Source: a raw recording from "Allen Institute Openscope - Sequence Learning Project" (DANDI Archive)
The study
Head-fixed mice on a running wheel passively watch three 2 s greyscale natural movie clips (A, B, C) while a multi-plane two-photon microscope images four visual cortical areas at two depths each. Sessions in random order come before and after training sessions with the fixed sequence A-B-C. The study asks whether cortical neurons come to predict a learned sequence, and whether this is common to several areas.

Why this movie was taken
It is one of many recordings, not chosen for what it shows. It is an excerpt of a training session with no earlier A-B-C training on record: repeats 208-218 of 500, 21 min in. Awake female mouse 703102, 134 days old (Cux2-CreERT2;Camk2a-tTA;Ai93), V1, 259 µm deep. GCaMP6f in upper-layer excitatory neurons brightens when a cell fires. Left: fluorescence, fixed contrast. Right: same field as dF/F against each pixel's median in this clip, 0% (black) to +33% (white), so steady brightness is not shown. Flickering speckle is noise. 142 frames, about 0.42 s apart, each averaging 4 raw frames; motion-corrected, smoothed; 1.21 µm per pixel. Clips run back to back: A begins at -1.2 s, B at 0.8 s, C at 2.8 s, then every 6 s each. Running speed (3 s means) is 38-54 cm/s throughout.

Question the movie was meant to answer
Which cells, if any, change in brightness during the clips, when, and is there any relation to the repeating sequence?

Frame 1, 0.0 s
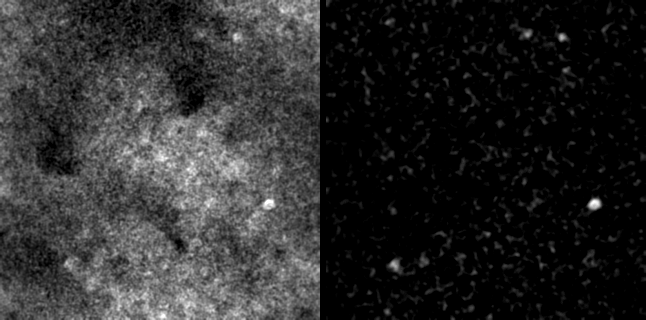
Excitatory neurons of upper visual cortex, about 259 µm down and so probably in deep layer 2/3 or near layer 4, carry GCaMP6f, whose fluorescence rises when spikes let calcium into the cell. In other mouse cortex work its signal halves within about 0.15-0.35 s after a visual response (PMC4177405), so a bright soma reports recent firing rather than single spikes. These cells combine thalamocortical and layer 4 input with recurrent and feedback input, while local inhibition keeps firing sparse. Dark, sharply bounded patches in the labelled tissue are probably blood vessels or their shadows, and the diffuse glow around them is mostly neuropil plus out-of-focus fluorescence.

The mouse is running fast, a state that in other V1 studies raises visual gain. The repeating A-B-C clips test whether cells follow particular image content, or come to anticipate what follows. No earlier training on this sequence is on record, but about 207 repeats have already passed.

Now, 1.2 s into A, activity is sparse: one compact soma stands far above its own median and is bright in raw fluorescence too. Two small spots across the field, one also visible in raw fluorescence, and a third on the opposite side are weakly raised; most of the tissue is at baseline. A single frame cannot tell a response to A from spontaneous or running-related firing.

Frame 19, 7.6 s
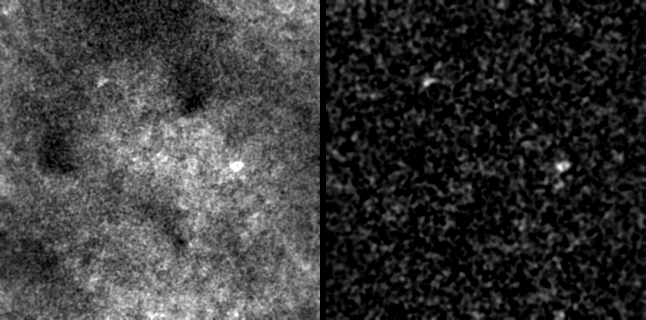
Different neurons take turns firing while most of the labelled population stays near baseline, as expected of sparse upper-layer coding under strong inhibition. The soma active at the start peaked late in A, about 35% above baseline, and faded through B over some 2 s, so it probably added a few spikes as it declined; it fired again late in C. A central neuron, silent through B, was strongly bright 1 s into C and declined slowly through the next A, so its early-A signal is probably calcium left over from C.

Other cells fired more briefly: a soma near the field edge 0.6 s into C, a small ring-shaped soma beside a vessel shadow late in C, and a cell near the centre just after A began. Another soma fired late in B, then more persistently from late A, and now in B only a weaker arc remains. A different cell has just brightened.

The first soma did not repeat its strong signal late in A or early in B. With running steadily fast, a broad arousal change probably does not explain this turnover, but clip-driven and spontaneous firing remain unresolved.

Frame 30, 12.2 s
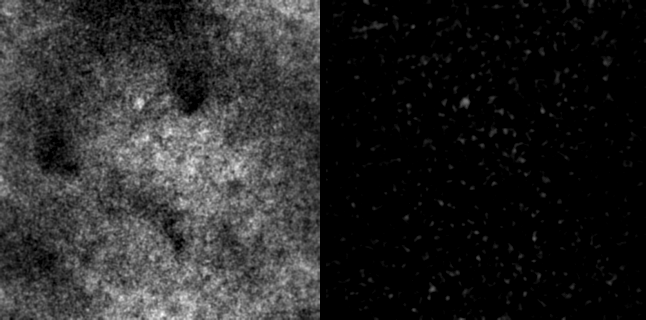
The soma that showed only an arc early in B fires again: it is strong late in B, stronger 0.5 s into C, then fades through C and is near baseline by early A. The growth across the B-C boundary implies added spikes rather than residual calcium alone. It also fired late in the previous B, making B-to-C timing a candidate, though its strong late-A signal is absent at 1.4 s into this A.

Three weaker cells repeat their earlier timing: the edge neuron rises again 0.5-0.9 s into C, the soma beside the vessel shadow late in C, and the near-central cell just after A begins. This hints at drive by particular clip content, but two cycles cannot separate it from chance, and anticipation even less so. Other cells fire without repeating, and the central neuron's strong C response and the first soma's in A are absent.

Fluorescence then falls across the field, as it did in the previous A clips, by nearly as much in dim tissue as in bright. Tissue neither moves nor defocuses enough to explain this; less monitor light reaching the detector is the simplest cause, with reduced neuropil activity possibly adding to it.

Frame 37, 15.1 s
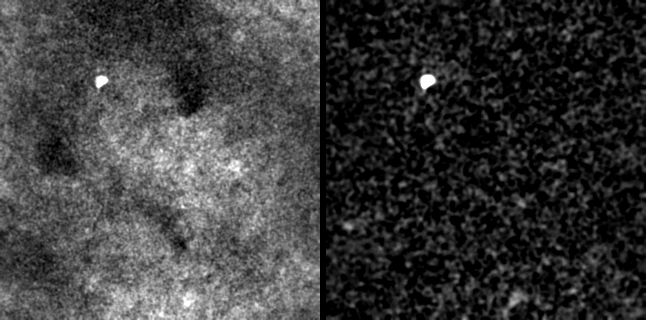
One neuron fires a sustained burst across the B-C boundary. Its soma is weakly raised 1.5 s into B, strong by 1.9 s, and brightest 0.3 s into C, nearly 50% above baseline, in raw fluorescence as well. GCaMP6f rises faster than this, so the 0.8 s climb probably means repeated spikes adding calcium, starting before C appears. It is the same soma that fired late in both earlier B clips, once briefly and once on into C, so this is its third cycle of late-B firing. Late-B image content could explain that as well as anticipation, and a fixed sequence cannot separate them.

Other cells fire briefly. A central soma peaks late in A and is nearly gone 0.2 s into B, while one at the field edge peaks then and fades by 0.7 s. Another soma is bright late in B but dims as the main cell brightens, which argues against a shared brightness change.

The field-wide dimming of A has reversed during B, as in the earlier cycles. That regularity ties it to the clips, through monitor light or neuropil activity, rather than to chance movement.

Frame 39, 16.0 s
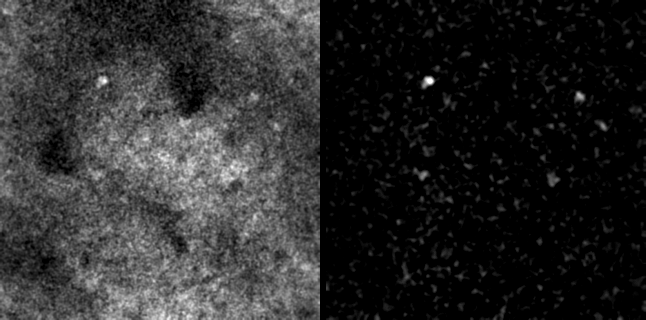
The B-to-C neuron has probably stopped its burst, or slowed to a few spikes, soon after C began. Its soma shrinks from clipped brightness 0.3 s into C to a small bright core by 1.2 s, at less than half its peak, in raw fluorescence too. A steady fall over nearly a second fits calcium being pumped out and buffered after a burst, plus GCaMP6f's own decay, so the residual glow need not mean current firing. Its spiking therefore seems confined to late B and the start of C, as in the previous cycle, rather than sustained by C.

As it fades, a soma across the field becomes active: at baseline 0.3 s into C, strong by about 0.8 s, weaker by 1.2 s. That brief transient suggests a short group of spikes, possibly driven by early-C content, but one occurrence cannot show this. Better evidence comes from the edge neuron active early in both previous Cs: it rises again by 0.8 s, more weakly, its third response at this phase.

Three fainter spots are now raised while the background is lower, so a shared brightening does not explain them; weak firing is possible, though they are seen in only one frame.

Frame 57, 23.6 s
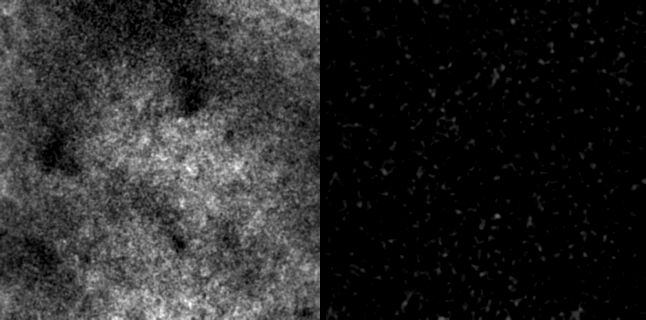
The B-to-C neuron responds only weakly this time, showing that its link to the sequence is unreliable. At 0.2 s into C its soma is under 10% above baseline, whereas at nearly the same phase a cycle earlier it was at its brightest. With the clips unchanged and running still fast, variable recurrent input or inhibition, or adaptation, may have kept it near threshold.

Other neurons keep their timing. One was strong 1.6 s into the previous C and is raised again late in this C, as in the first two cycles. The soma beside the vessel shadow has now brightened about 10-14% late in all four Cs, and the near-central cell just after the last four A onsets. Several further somata join late in C, one of them for the third time, so clip content probably sets when part of this group fires, though not how strongly. The early-C edge neuron is fainter than before.

Another soma is active about 1 s into B, where it also fired in the first and third cycles. One near the field edge is strong 0.4 s into A and soon gone. By 0.8 s into the present A no soma stands out.

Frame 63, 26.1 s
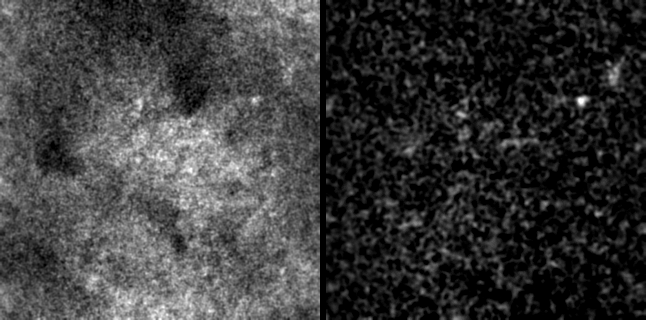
The population stays quiet through the rest of A and into B, then a few neurons fire in B. No soma stands out 1.2 s into A, the phase at which the first soma was strong when the movie opened, so its A signal again fails to recur. The neuron that fired early to mid B in most earlier cycles does recur, about 13% above baseline 0.9 s into B, which supports drive by B's images.

One compact soma is at baseline 0.9 s into B and strong by 1.3 s, in raw fluorescence too. This abrupt onset fits a short burst beginning within about 0.4 s; the same soma fired early in C two cycles ago. A broader patch near the field edge and a weaker central spot rise with it, probably from other cells or processes. Shared late-B drive is possible, but one occurrence cannot show it.

Diffuse fluorescence had recovered around B onset, before these cells lit up, as in every cycle so far. Vessel shadows lighten nearly as much as neuropil and the tissue stays in place, so added monitor light fits best, with B-driven neuropil activity possibly contributing.

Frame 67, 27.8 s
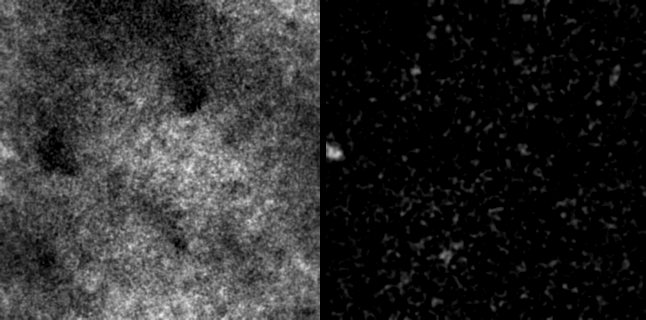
Firing passes rapidly between different neurons across the B-C boundary, with no sign of the sustained B-to-C burst. The compact soma that lit up late in B falls from about 15% to near baseline within 0.4 s. That suits a few spikes followed by ordinary clearance, since in other mouse cortex work GCaMP6f halves within about 0.15-0.35 s (PMC4177405).

Another neuron at the field edge is very bright 1.7 s into B, in raw fluorescence too, leaves a small residue 0.1 s into C and is gone by 0.5 s. On the opposite edge, a soma first appears 0.5 s into C and strengthens by 1 s, which suggests added spikes after C began. Both are cut by the field border, but the tissue hardly moves, so their changes are probably real.

Neither is the B-to-C neuron, whose link to the sequence weakens further, and the early-C edge neuron is also nearly silent this time. C content could drive the newest cell, but one clear response cannot separate that from spontaneous firing.

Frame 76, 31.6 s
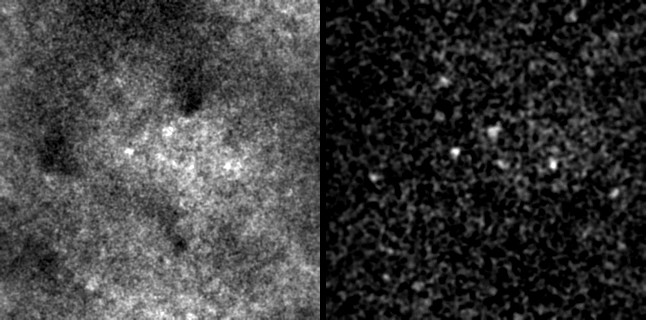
A loose group of neurons becomes active early in B, the largest simultaneous group so far, after a mostly quiet A. By 0.3 s into B, several separated somata are raised. By 0.8 s, those at the field margins have faded or left only residues, while a central soma lights up and two neighbours strengthen, each visible in raw fluorescence. This staggered rise and fall suggests short bursts in different cells rather than one synchronous event. Background is raised too, but it was similarly raised 0.2 s into A with no bright soma, so shared brightening alone does not explain them.

Early-B content may drive this group, through shared thalamocortical or recurrent input. However, no comparable group appeared at nearly the same phase one and four cycles earlier, so chance co-activity is equally possible. By contrast, the small soma beside the vessel shadow brightened about 11% late in the preceding C, as in all four earlier Cs; it is the first neuron seen to follow the sequence every time.

The border soma active in C fades, brightens again 0.6 s into A, then fades. With the tissue steady, renewed firing is likely, so a C-specific response looks less likely.

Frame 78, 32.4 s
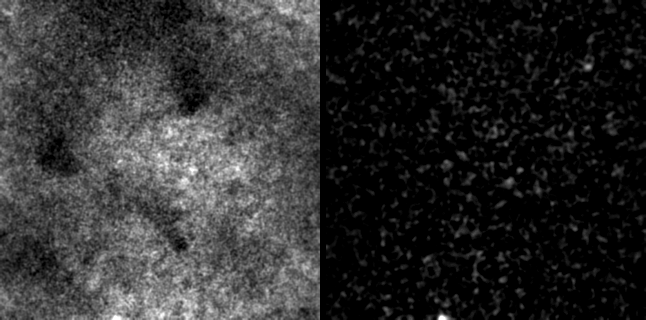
The early-B group breaks up within about 0.8 s, its neurons dropping out at different times. The central soma keeps brightening until 1.2 s into B, about 25% above baseline and clear in raw fluorescence too, so it probably fired more spikes after its neighbours had begun to fade. It also fired at this phase four cycles ago. One neighbour has already vanished by then, another is weaker, and a faint elongated patch has appeared nearby, which fits brief, staggered firing.

By 1.6 s into B the central soma is down to about a fifth of its peak. In other mouse cortex work GCaMP6f signals halve within about 0.15-0.35 s (PMC4177405), so spiking need only have stopped just after the peak. The B-to-C neuron's slower fade earlier therefore suggests a larger calcium load or a few trailing spikes. Background has dropped as well, as late in every B so far.

A soma cut by the field border is now bright in raw fluorescence as well. The border neuron seen at nearly this phase one cycle ago lay on a different side of the field, so this is another cell, and no late-B link follows.

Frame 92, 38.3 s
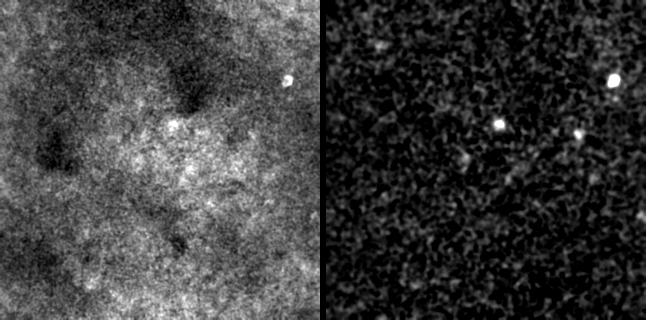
Three separate neurons fire together late in B, after a cycle in which single cells took turns. At 1.5 s into B a soma near the field edge is very bright, with a soma near the centre and a weaker one between them also raised. The central one was already firing 1.1 s into B, before the other two, and none stood out at 0.6 s, when the background was already raised, so shared brightening does not explain them. In raw fluorescence the edge cell shows a ring with a darker centre, as expected of cytosolic GCaMP6f largely excluded from the nucleus.

That edge cell also fired late in the preceding C and was nearly silent through A and early B. It therefore fired a second bout in a different clip, which argues against preference for one clip. Between bouts, a neighbour was strong early in A, where it had also fired three cycles ago. The soma beside the vessel shadow again brightened late in C, its sixth time in six cycles, whereas the early-C edge neuron and the early-A cell failed to respond.

Late-B co-firing recalls that of two cycles ago, but last cycle lacked it, so chance remains possible.

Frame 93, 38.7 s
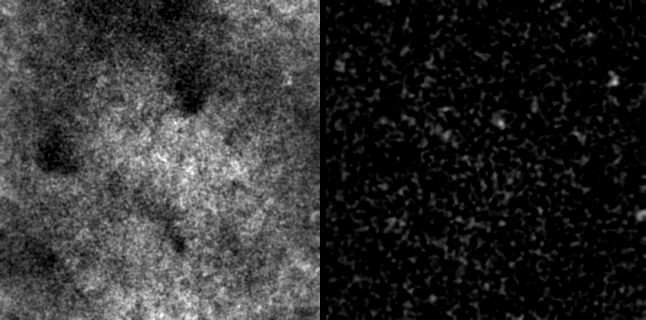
The three late-B neurons lose most of their signal together, so their firing has probably stopped or slowed sharply before C begins. By 1.9 s into B, each soma has shrunk from a compact bright spot to a faint, irregular residue, and the edge cell is only weakly visible in raw fluorescence. Each falls to roughly 30-45% of its former signal in 0.4 s, which calcium clearance alone can produce, since GCaMP6f halves within about 0.15-0.35 s in other mouse cortex work (PMC4177405). Local inhibition may have cut their bursts short, but nothing here reports it.

Background fluorescence falls too, as it does late in every B, yet the tissue neither moves nor loses fine detail, so a focus shift does not explain the loss. The near-simultaneous end could reflect a shared drop in late-B drive, or just three short bursts that happened to end together.

A cell cut by the field border stays weakly raised. The B-to-C neuron is silent at this phase, where four cycles earlier it was already strong, so it does not lead into C reliably.

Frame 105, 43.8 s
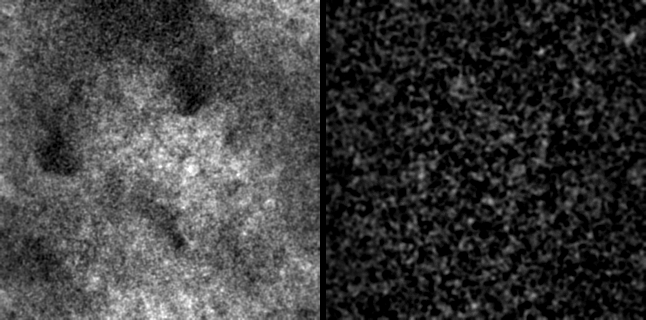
The B-to-C neuron bursts again after several cycles of near silence. It is silent late in B, reaches over 40% above baseline 0.3 s into C, near its earlier peak phase, and stays raised into the next A, so it probably kept firing. Without its late-B ramp, this burst could be driven by C's first images. Near the field edge another soma fires by 0.7 s into C and leaves a faint residue.

The edge cell active late in B is raised again late in C, close to its phase one cycle ago, so late-C drive is a candidate, though it also fires in B. The late-C neuron of the early cycles and the soma beside the vessel shadow rise with it; the latter has done so in all seven Cs.

The soma then strong 1.3-1.7 s into A is the one bright when the movie opened, at the same phase. It stayed silent through the A clips between, so its A drive is at best intermittent.

By 1 s into B no soma stands out, so the early-B group does not recur. Diffuse fluorescence is higher early in B, as in every cycle, and almost uniformly so, which fits monitor light better than focus.

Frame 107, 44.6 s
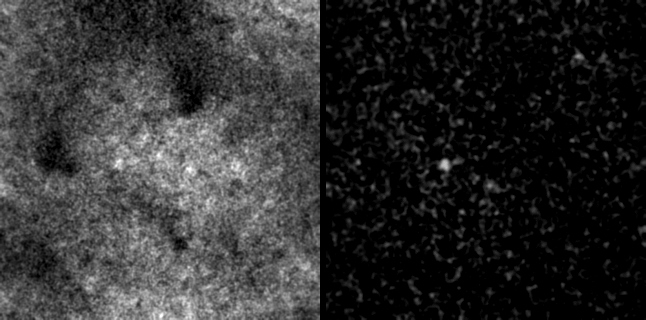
Neurons fire in two successive sets late in B, replacing the quiet seen at 1 s into the clip. By 1.4 s, a compact soma is very bright and another across the field is strong, each with a raw-fluorescence counterpart; a spot on the opposite side and the edge cell active in the last late B are raised too. By 1.8 s all have faded and a different soma, at baseline before, is bright in both views, with a weaker neighbour. It brightens while the background falls, so it probably did fire a few spikes.

Several cells have now been active together late in B in three of the last four cycles. The edge cell is raised in all three, by about 12%, 43% and 12%, while most of its partners change, so shared late-B drive reaching a variable subset gains some support.

The first set falls to a third or less of its signal in 0.4 s, as expected of GCaMP6f once brief firing ends. Background also drops late in every B, with no movement or loss of focus; monitor light or clip-linked neuropil activity could cause that.

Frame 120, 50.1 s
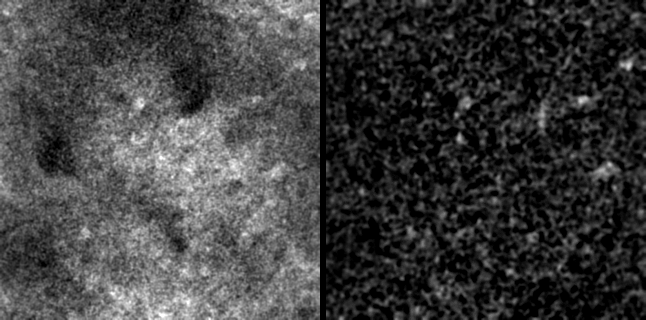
Firing continues as brief turns, but several cells keep to their earlier phases. The early-C edge neuron responds strongly again 0.6 s into C, after four cycles of weak or absent responses, and fades through C. The soma that opened the movie peaks about 30% above baseline 1.1 s into C and is fading by 1.5 s, when another cell lights up beside it; neither is the edge cell raised late in earlier Cs. The soma beside the vessel shadow rises late in C for the eighth time in eight cycles, and a close neighbour is briefly much brighter.

An irregular soma is then strong 0.3 s into A. It is the cell raised at this phase in most earlier cycles, next to the one that fired late in B. Such fixed timing with changing strength suggests clip-driven input whose gain varies. Different cells follow late in A, and one very bright border soma 0.4 s into B is gone by 1.3 s.

Several separate spots are now raised, some with raw counterparts. This again fits group activity later in B, but they are weak against a brighter background, and an elongated streak could be a process or noise. Diffuse fluorescence was again lowest in the middle to late part of A.

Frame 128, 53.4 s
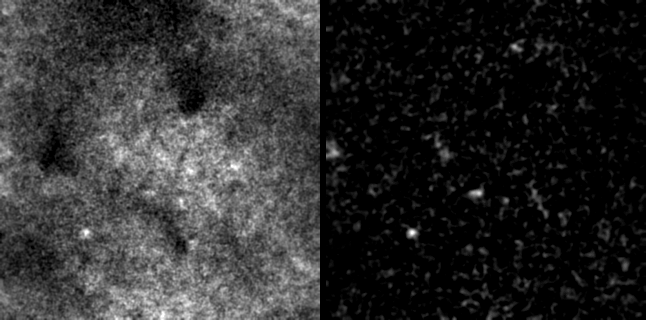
One neuron bursts around C onset and then clears its calcium slowly. Its soma is at baseline 1.7 s into B, already strong 0.1 s into C, about 40% above baseline by 0.5 s, and shrinks to a small core 0.6 s into A. A decline lasting some 2 s is much slower than GCaMP6f decay, so it probably kept firing through C. It lies nearly 190 µm from the B-to-C neuron, which is silent, so B-to-C timing here has passed to a different cell.

The weak group from 1.3 s into B has not built up 0.4 s later, which weakens a shared late-B drive. Only a border soma is then very bright, at the place and phase of one four cycles ago, so a late-B link for that cell revives.

The early-C neuron fires again. Late in C, about six other somata are raised together, one very strongly, and the vessel-side neuron rises for the ninth time in nine cycles, so C's images probably drive part of this group. Most fade by early A, when the early-A cell fires for the eighth time in nine A onsets, though weakly or doubtfully in two of them, together with a new neighbour.

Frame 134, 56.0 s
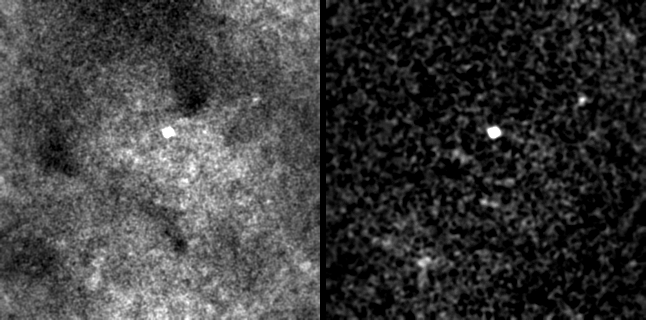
Firing passes from neuron to neuron through late A, pauses around B onset, then resumes with a strong burst in one cell. The soma still raised 0.6 s into A fades over about 1 s, as calcium clearance would produce. Another soma beside a narrow vessel shadow is strong 1.5 s into A, weaker 0.4 s later and at baseline 0.3 s into B, which suggests a short group of spikes; it was faintly raised late in the previous A too.

A soma across the field is raised 0.7 s into B, then a neighbour that also fired 1.3 s into B in the previous cycle and four cycles before that. A central soma goes from baseline to clipped brightness between 0.7 and 1.2 s, in raw fluorescence too, so it probably fired several spikes in quick succession. It is the central cell that peaked at this phase four cycles ago and, more weakly, in the second cycle. Mid-B drive that only sometimes reaches threshold would explain this.

Diffuse fluorescence again moves from low late in A to higher in B, as in all ten cycles. Most of the rise is equal in dim and bright tissue, as leaked monitor light would be, though B-driven neuropil activity may add to it.

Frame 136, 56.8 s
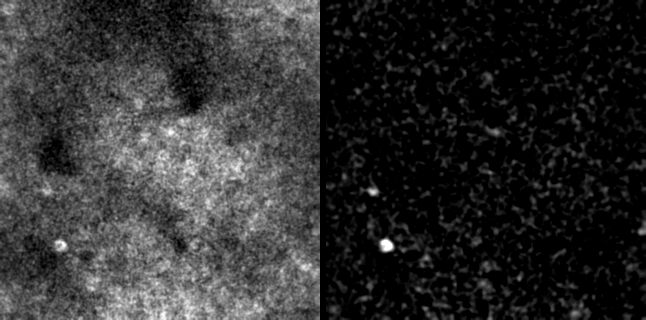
Firing passes from the central neuron to two cells near the opposite field edge as B gives way to C. The larger of these is at baseline 1.2 s into B, raised by 1.6 s and clipped at the B-C boundary, where raw fluorescence shows a ring around a darker centre, as expected of cytosolic GCaMP6f. Its continued climb implies added spikes and began before C. Its smaller neighbour strengthens alongside it, and both rise while the background falls, so shared brightening does not explain them. Its timing resembles the B-to-C neuron's, but it is a different cell about 200 µm away, and also distinct from last cycle's boundary cell some 30 µm from it. Three neurons have thus fired around this boundary in different cycles; late-B images could drive them as well as anticipation.

The central soma drops to less than half within 0.4 s and is barely raised by the boundary. It is the cell that peaked and faded at these phases four cycles earlier, which makes mid-B drive a candidate. Such a loss is ordinary for GCaMP6f once spiking stops, and needs no change of focus.

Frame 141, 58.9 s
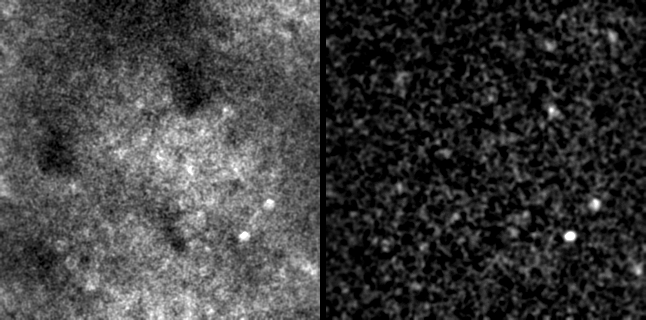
Firing passes in relay from the neuron active across the B-C boundary to other cells through C. That neuron is brightest 0.4 s into C, so it kept firing, or its calcium was still accumulating, just after the boundary. It then fades over more than 1 s to almost nothing as A begins; last cycle's boundary cell, a different neuron, stayed bright longer. Its smaller neighbour is gone by 0.4 s, so any shared burst was brief.

A nearby soma jumps from baseline to clipped brightness within 0.4 s of C onset and fades after 0.8 s. It is the cell that burst early in C three cycles ago, and the early-C edge neuron fires with it, at its strongest yet, so C's first images probably drive both.

Across the field, the soma that opened the movie rises by 0.8 s, stays clipped from 1.3 to 1.7 s and declines as A begins, implying repeated spikes. The vessel-side neuron brightens late in C as in all nine earlier cycles, almost 20% this time. A neighbour of the opening soma is raised 1.7 s into C and very bright 0.1 s into A. Because it began before A, late-C drive, anticipation or chance could explain it better than A's images.

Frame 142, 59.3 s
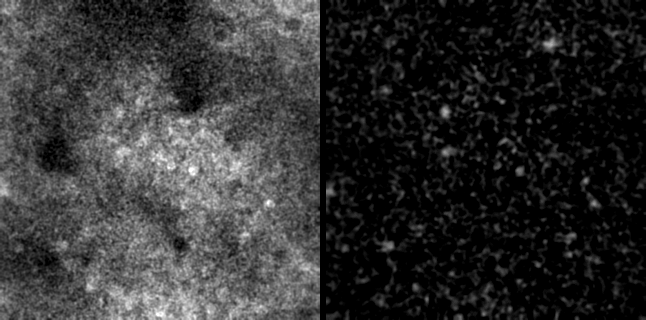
Neither late-C neuron keeps firing strongly into A. By 0.5 s into A, the soma that was very bright 0.4 s earlier has lost over half its signal and leaves a faint, patchy residue, and its neighbour, already declining, keeps only a small core, also visible in raw fluorescence. Both stay in place and the tissue keeps its fine detail, so clearance of calcium after spiking stopped explains the loss; GCaMP6f is fast enough for it.

Against a falling background, a soma across the field, weakly raised at A onset, strengthens, which suggests added spikes, and the early-A cell is raised about 10% again. A few fainter spots also appear, probably weak firing.

Over these ten cycles most neurons take brief, irregular turns, but a few keep to the sequence. The vessel-side neuron rose late in all ten Cs, the early-A cell soon after most A onsets, and the early-C neuron in most Cs with changing strength. Their timing suggests drive by clip content; with a fixed order, anticipation is neither shown nor excluded.

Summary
The GCaMP6f-labelled excitatory neurons of V1 fire sparsely. Visual and recurrent input brings a few cells to threshold at a time, probably with inhibition keeping the rest quiet. Spikes admit calcium faster than cells clear it, so a soma brightens within about 0.4 s and loses half or more of a brief signal in a similar time; fades of one to two seconds imply large bursts or trailing spikes.

Over ten cycles, most neurons took brief, irregular turns. One neuron burst around the B-C boundary near 9 and 15 s, was weak at 21 s, then silent until it burst again just after C began at 39 s. The boundary bursts near 51 and 57 s came from two other cells. The soma bright at the start fired again late in A near 42 s and in C near 46 and 58 s. A loose group fired early in B at 31.1-31.6 s, and three somata late in B at 38.3 s. Against this turnover, a few weaker cells fired at the same clip phase again and again. Running stayed fast, so changes between running and rest do not explain the turnover.

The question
Yes, some cells are related to the sequence. A small soma beside a vessel shadow brightened 9-19% at 1.4-1.7 s into C in all ten cycles. A near-central cell rose within 0.5 s of A onset in about eight of ten cycles, and an edge neuron 0.6-0.9 s into C in most, strongly in six. Another fired late in C in six cycles, and one early to mid B in five or six. Timing in each exceeds that expected when cycles are shifted at random. Of 157 active sites, about 23% pass such a test (p < 0.01), against 5% of random tissue positions. The largest bursts, including the B-to-C neuron's and the opening soma's, do not pass it. Clip-driven firing is the simplest reading. Anticipation is not shown: order never changes here, so late-C firing could reflect C's images.

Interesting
1. Phase-locked cells keep their timing while their strength varies; the early-C neuron nearly fell silent near 27-40 s and then recovered. In other V1 work, responses to repeated movies are episodes stable in time but unstable in gain, over weeks (PMC8397750). Confidence in the timing is high, in the cause low. Analyse all 500 repeats with pupil and eye position.

2. The vessel-side neuron could be responding to late C or expecting A. At the matching place in a later fixed-order session it rose 2-10% late in all ten Cs, but only 0-5% in six Cs of a random-order session. The mouse was still in both and the focal plane may differ, so confidence in an order effect is low. Compare C after B with C after other clips in many trials, on the same day.

3. Diffuse fluorescence follows the clips in every cycle, lowest in mid to late A and highest in B. Most of the change is equal in dim and bright tissue, and a similar profile appears in another mouse's PM, so monitor light leakage is the likely main cause; movement and focus are not. A smaller part scales with tissue brightness and could be neuropil activity. Confidence is moderate. Repeat with the laser shuttered.

